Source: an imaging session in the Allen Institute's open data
# Motor cortex through an hour of almost free water

A single neuron in the motor cortex of a mouse was wired to a water spout, so that its activity pulled the spout toward the mouth. The spout arrived on 309 of 310 trials. That looks like mastery, but the neuron hardly needed to take part. Its threshold lay within the noise of the measurement, and noise alone would probably have delivered water on nearly every trial. The neuron's activity did not grow. It began with a response to the start of each trial, and lost it.

The session therefore became a different experiment. It shows the upper layers of motor cortex in an animal that receives water about every ten seconds until she begins to lose interest. The cells take turns in a sequence that runs from each drop to the next trial. As drinking wanes, that sequence is rearranged: one cell responds a second and a half sooner, another weakens, and a third starts to stay active while the mouse waits.

## The circuit and the task

Layer 2/3 of motor cortex combines input from sensory cortex and thalamus and feeds the deeper neurons that project to the brainstem and spinal cord. Other work shows that its cells can be brought under operant control quickly. In this same task, the activity of the rewarded cell, called the conditioned neuron, rose on average 2.2-fold within 40 trials, while most neighbours changed little (Daie and colleagues, 2026, bioRxiv preprint).

Here, 19 hand-picked cells were followed 125 µm below the surface of primary motor cortex, in a head-fixed female mouse four and a half months old. She carried the red calcium indicator jRGECO1a under the Thy1 promoter, which labels mainly excitatory pyramidal neurons (Dana and colleagues, 2018, PLoS One). She was also engineered to give genetic access to noradrenaline neurons and had received a virus near their brainstem nucleus, but nothing here is an identified noradrenaline signal. Responses are given as a percentage of each cell's resting fluorescence, which includes some glow from the surrounding tissue.

Each trial began with the spout withdrawing and a sound. Whenever the conditioned neuron's fluorescence exceeded a threshold, the spout stepped forward, faster for a brighter signal. If it covered 6 mm within ten seconds, a lick released water. The next trial began only after two seconds for drinking and after the signal had stayed below threshold for half a second.

In a first run of 12 trials the threshold was so low that this quiet period rarely came, and the mouse waited a median of 28 seconds from each drop to the next trial. Raising the threshold cut the wait to 4.8 seconds. The findings come from the 51 minutes and 306 rewards that followed.

## The conditioned neuron sped up the water but was not needed for it

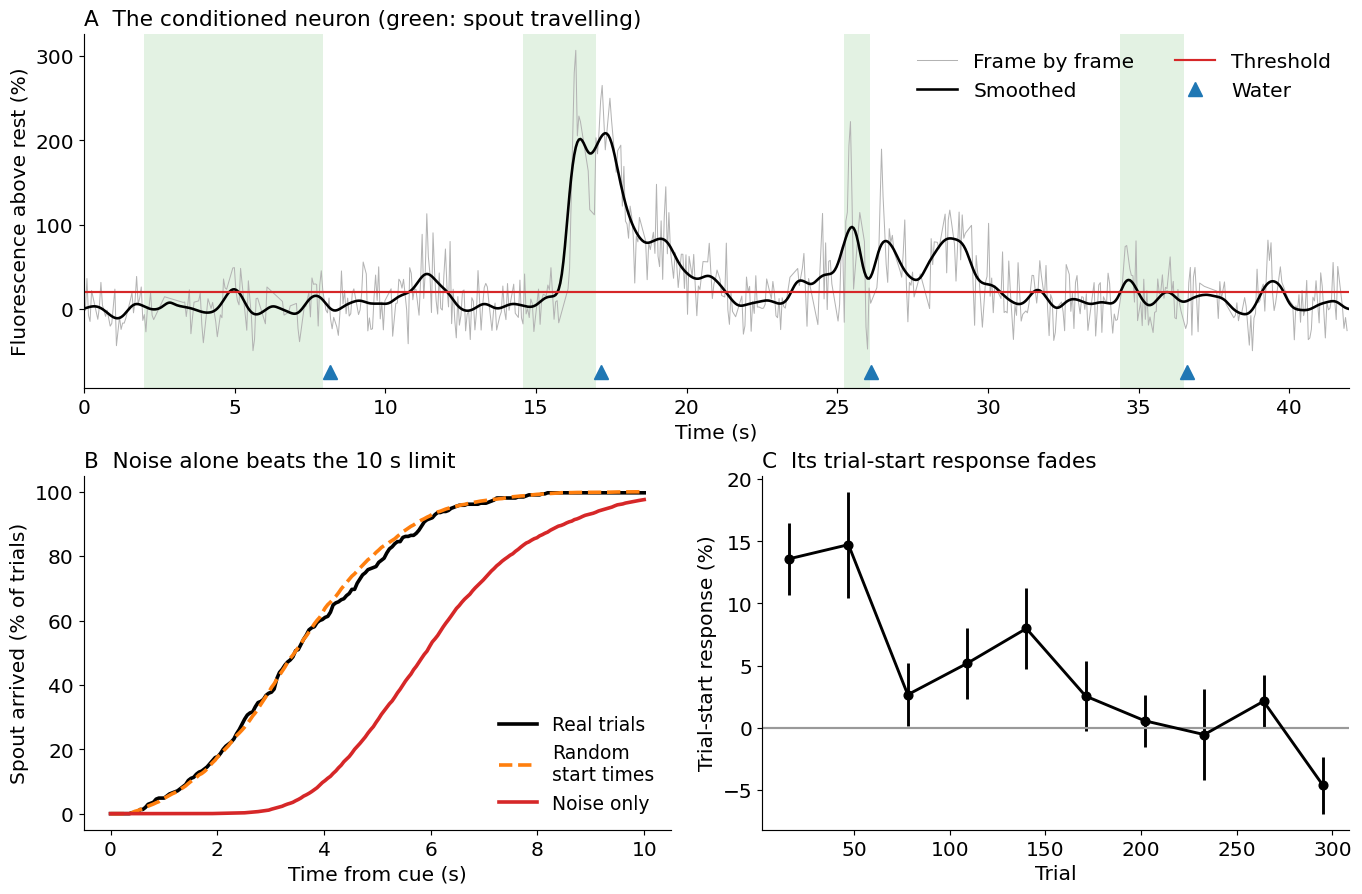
The conditioned neuron was a live, active cell, with bursts reaching 200% above rest. It also did steer the spout. Replaying its signal through the rule of the task reproduced the travel times of individual trials with a rank correlation of 0.88, whereas no other cell exceeded about 0.4.

But the threshold sat 20% above rest, and the signal jittered from one image to the next with a standard deviation of 23%. The spout responded to upward flickers and ignored downward ones, so it worked as a ratchet. A simulated silent cell with the same jitter brought the spout home on 98% of trials. The exact figure depends on the cell's true resting level, but even a level 7% dimmer gave 73%. Real activity mainly bought time, shortening the median journey from 5.9 to 3.5 seconds.

The neuron did not aim that activity at the trials. Simulated trials started at random moments in its recording also took 3.5 seconds. Of its 46 large bursts, 37% began while the spout was travelling, and travel took up 37% of the session.

The jitter is probably photon noise from a dim image. The records, if accurate, list excitation at 920 nm, well short of the 1,100 nm at which this mouse line was characterised. Whatever the cause, the hit rate says almost nothing about learning.

## Its response to the start of a trial faded away

Early on, the conditioned neuron did react when a trial began. In the first third of the run it brightened by 10% over the following second. That response fell to 4% in the middle third and to −1% in the last, each with a standard error near 2%. The decline was consistent across ten successive blocks of trials (rank correlation −0.90). Large bursts also thinned out, from 25 in the first 17 minutes to 10 and 11 in the next two such periods. Median travel time went from 2.8 seconds to 4.0 and then 3.5, although the slow middle stretch largely reflects a passing 4% sag in resting brightness.

Bleaching is an unlikely explanation for the fading. The cell's resting brightness was the same in the first and last thirds, and so was the level it reached just after water.

The change runs opposite to the usual result in this task. One plausible reason is that a burst earned only slightly earlier water, so little reinforced it. A burst after the reward even carried a cost, since it postponed the next trial. But a cell with no control over the spout lost its trial-start response too, going from 7% to −3%. That points toward something more general, such as habituation to the sound or declining thirst, and one session cannot separate these causes.

## A sequence follows each drop

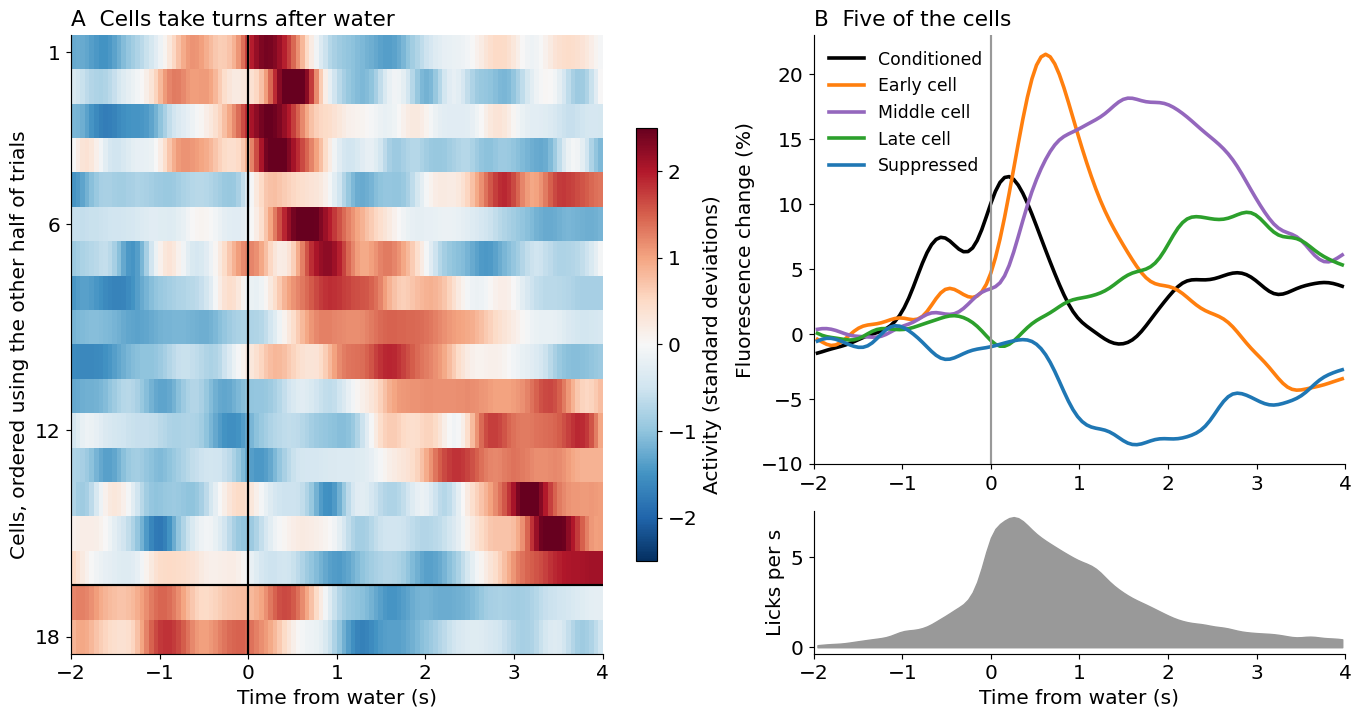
Eighteen of the 19 cells changed their activity around the reward more than they did around randomly shifted times. Sixteen rose and two fell. The typical rise was about 6%, and only four exceeded 10%. The rising cells peaked at widely different moments, from 0.2 to about 4 seconds after the water. Their order repeated between odd and even trials (rank correlation 0.89), with a typical cell's peak differing by only 0.2 seconds. Every drop came with a bout of licking, so the sequence could belong to either.

Three clear examples serve as landmarks. An "early cell" peaked at 0.6 seconds, 22% above its level before the reward, while licking was vigorous. A "middle cell" peaked broadly around 1.5 seconds, at 18%, as the drinking bout ended. A "late cell" peaked near 2.9 seconds, at 9%, when most licking was over. The more strongly suppressed of the two falling cells dipped by about 9% at 1.7 seconds, or 6% leaving aside its rare giant bursts.

The sequence ended when the task interrupted it. The late cell and another that rose still later both dropped by 5–6% once the next trial began. When that trial was delayed, both were still about 6% up between five and six seconds after the water. Part of this population thus prefers the pause between drinking and the next trial.

The early cell is not simply a water detector. It rose by 10% around 157 isolated licks at a dry spout, and by 12% when the spout withdrew and the sound played. The middle and late cells showed no net rise around dry licks. A reasonable guess is that the sequence follows the stages of a drink, from tongue contact through swallowing to settling down, with each cell receiving a different mix of touch and movement signals. These cells need not be driving one another.

The conditioned neuron heads the sequence with two humps. The first, about half a second before the water, is built in, because the spout arrives when that cell has just been bright. The second, 0.2 seconds after the water, is only partly so. Simulated trials at random times produced about half of that elevation and no second hump, so the cell probably also responds to the spout's arrival or the first licks.

The brain moved slightly during licking, but most of each cell's reward profile remained after allowing for that motion, which was measured only once a second. Seventeen cells stayed modulated after removal of the signal common to all of them, which argues against a shared background glow. Still, the sequence is a modest average tendency. Trial starts, rewards and licks together predicted at most 16% of any cell's activity beyond the imaging noise, and about 1% in the typical cell.

## As drinking wanes, the sequence is rearranged

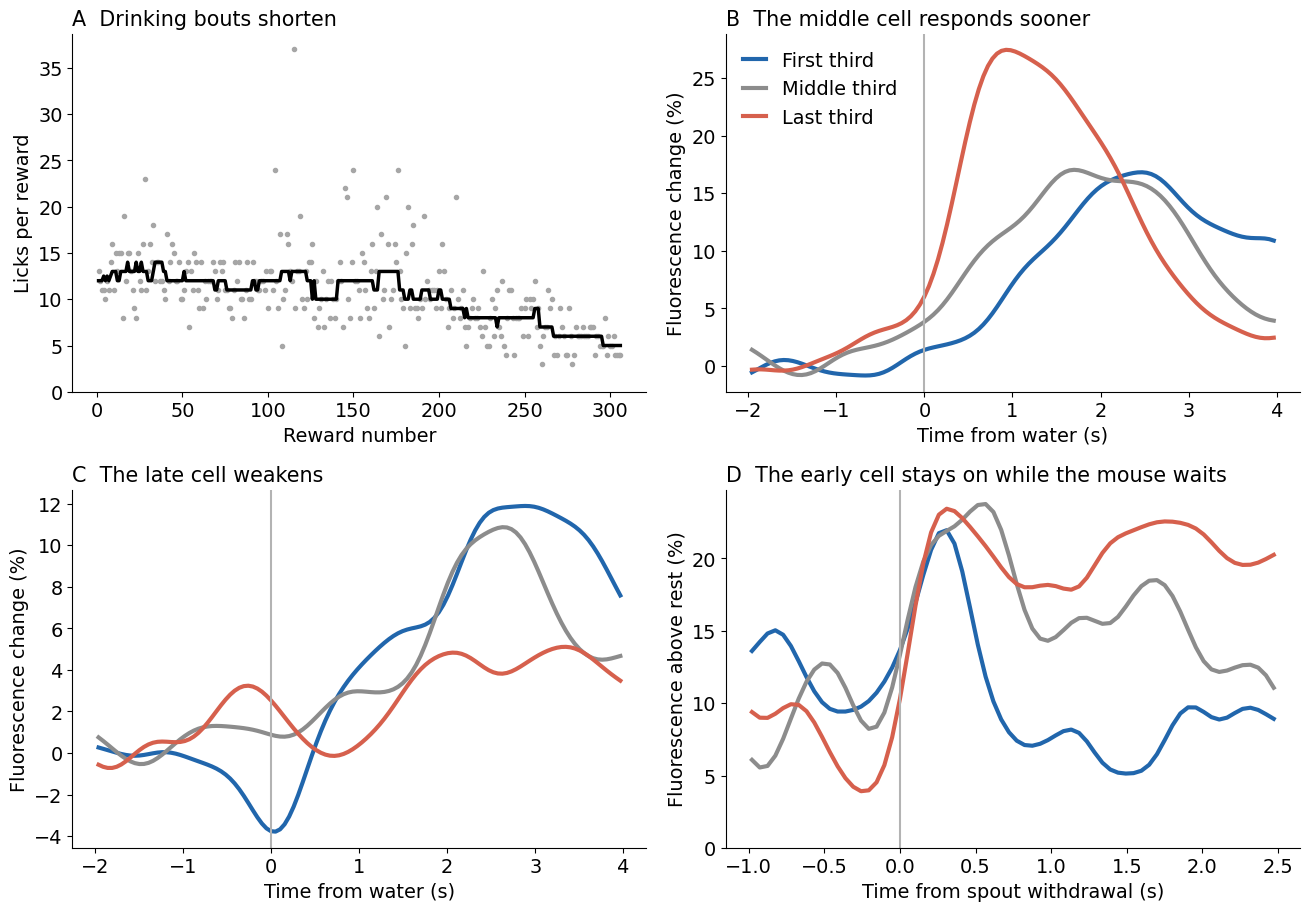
The mouse's interest in water fell visibly. In the first third of the rewards she licked the spout before it had fully arrived on 94% of trials, and in the last third on 36%. Her median drinking bout shrank from 12 licks lasting 1.9 seconds to 7 licks lasting 0.9 seconds. Even in the last third she typically took the water 0.13 seconds after the spout arrived, though near the end she ignored it on three trials in a row. The rhythm of the tongue stayed at six to seven licks per second, so what changed was when she started and stopped. Satiety is the obvious reading, although fatigue and elapsed time advance along with it.

The cortex did not simply grow quieter. The middle cell's peak moved from 2.5 seconds after the water to 1.7 and then 0.9 seconds. The advance was about 1.5 seconds, and is very unlikely to have been less than 0.8. Its response between 0.3 and 1.2 seconds grew fivefold, from 5% to 26%, while its late tail halved. A second mid-sequence cell also moved forward, from 1.5 to 0.3 seconds.

The late cell behaved differently. It kept roughly its timing but lost half its response, from 11% to 5%. The last cell in the sequence gained instead, from about 1% to 7%. So the cells changed in strength as well as in timing. Overall, three or four cells changed their reward profile convincingly between the first and last thirds, and at least four more did so at a weaker level of evidence.

It is tempting to call the middle cell a stop signal for licking, since its peak and the end of the bout moved forward together. From one drink to the next, however, the link was loose. Among trials from the same part of the session, a bout that ran a full second longer delayed the response by only about 0.3 seconds, with an uncertainty reaching from almost nothing to 0.65. The cell tracked the slow change across the hour much more closely than the last lick of a particular drink.

My guess is that a slowly changing state alters either the input to this cell or a movement that the spout cannot register, such as swallowing or closing the jaw. A change in focus could scale a response, but would not readily shift it by more than a second.

## The early cell comes to stay on through the wait

The early cell changed in another way. At first it answered the start of a trial with a brief pulse, over in about half a second. By the end, the pulse opened a plateau that lasted as the spout crept forward.

This is clearest in the roughly 200 trials with no spout contact and no water in the first 2.5 seconds. Between 1 and 2.3 seconds into those trials, the cell was 8% above rest in the first third of the run. It was 15% above in the middle third and 21% above in the last, with standard errors near 2%. No other cell developed a comparable plateau. The opening pulse reached much the same height throughout, 20–24% above rest, while the level just before the trial sank from 12% to 7%. The cell's activity thus shifted out of the pause between trials and into the wait for the spout.

Its response to water did not wear off, measuring 18% in the first third and 24% in the last, although it became briefer. Pyramidal neurons in motor cortex have been reported to habituate to reward over days of conditioning (Lee and colleagues, 2022, eLife). Within this single hour, some cells weakened and this one did not.

Because the early cell also responds around single licks, its plateau may reflect a mouth posture or small movements that never touch the spout. It might instead reflect holding the tongue back, since anticipatory licking was disappearing at the same time. Both ideas are guesses. The measured fact is that activity during the wait can grow while an animal's visible eagerness declines.

## The largest bursts keep no fixed place in the trial

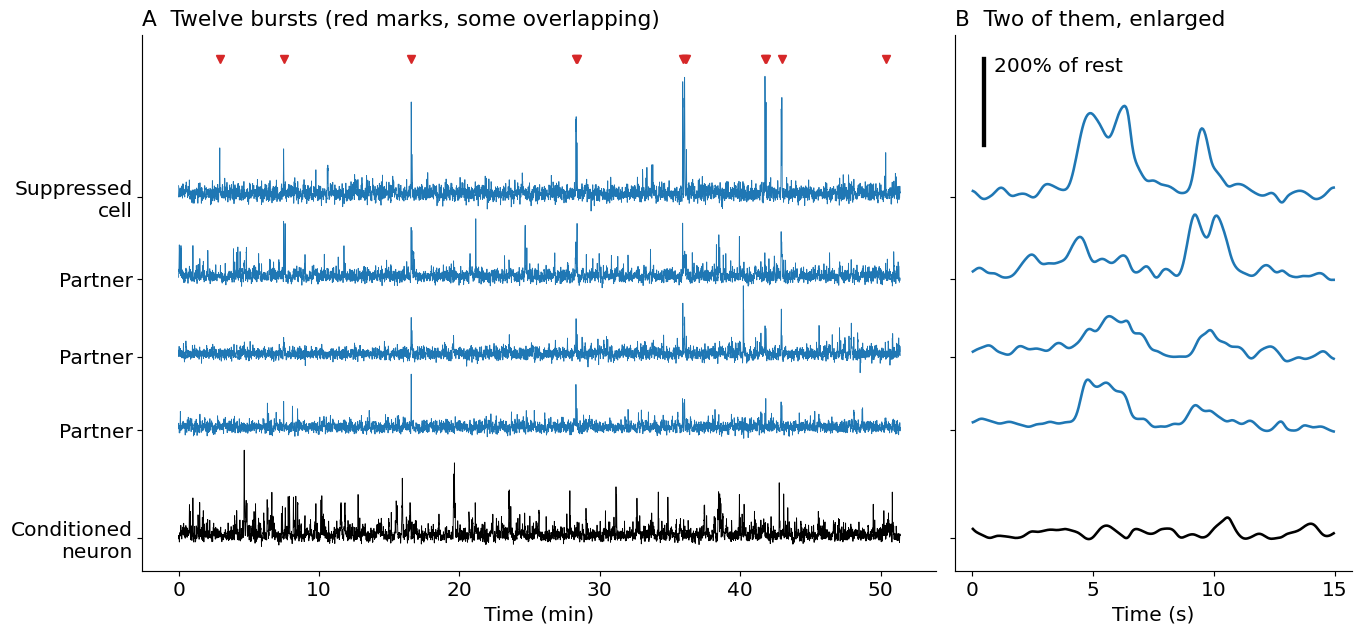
The cell that was most suppressed after water spent nearly the whole session close to rest. Twelve times, in eight separate episodes, it erupted to between 100% and 280% above rest, typically for about 1.4 seconds. The biggest of these bursts were the largest signals in any cell, more than ten times the strongest average reward response.

Three other cells joined in, rising by an average of 36%, 39% and 53%, each on at least ten of the twelve occasions. Three more showed smaller increases of 11–17%. The conditioned neuron stayed out. The same four cells also burst together once during the short first run.

These moments account for most of what the four cells have in common. Their average pairwise correlation was 0.27, and it fell to 0.07 when the 3% of the session around the bursts was left out. Each cell had its own time course within an episode, and their image-to-image noise was independent, so they are not one cell counted four times.

The bursts came anywhere from 0.3 to 14 seconds after the last reward, with or without spout contacts. The brain was displaced somewhat more than usual, about 0.6 µm against 0.3 µm, which seems far too little to triple a cell's brightness but hints that the mouse was moving. Body movements were not available, but a plausible guess is an occasional action such as grooming or a shift of the forelimbs. If so, these cells belong to an action that the task never asks for, and their small reward responses are a poor guide to what they do.

## The conditioned neuron has a steady partner

Most pairs of cells were nearly independent. The median correlation among the 171 pairs was 0.05, a value that imaging noise pulls downward. Outside the bursting quartet, the strongest pair was the conditioned neuron and one other cell, at 0.32. That partner was strongly active during 35% of the conditioned neuron's large bursts, compared with 7% of random moments.

Shared timing in the task did not explain the link, which remained at 0.30 once responses to trial starts, water and licks were removed. Nor was the partner a mere copy: 12 of its own 29 bursts came while the conditioned neuron was nearly quiet. The coupling was 0.32 in the first half of the run and 0.31 in the second, even though the conditioned neuron's trial-start response disappeared in between.

Common input or a local connection could each produce such a pair. Cell positions were not available, so it is unknown whether the two were close neighbours. For this one cell, at least, when it fired within the task changed within an hour while the company it kept stayed the same.

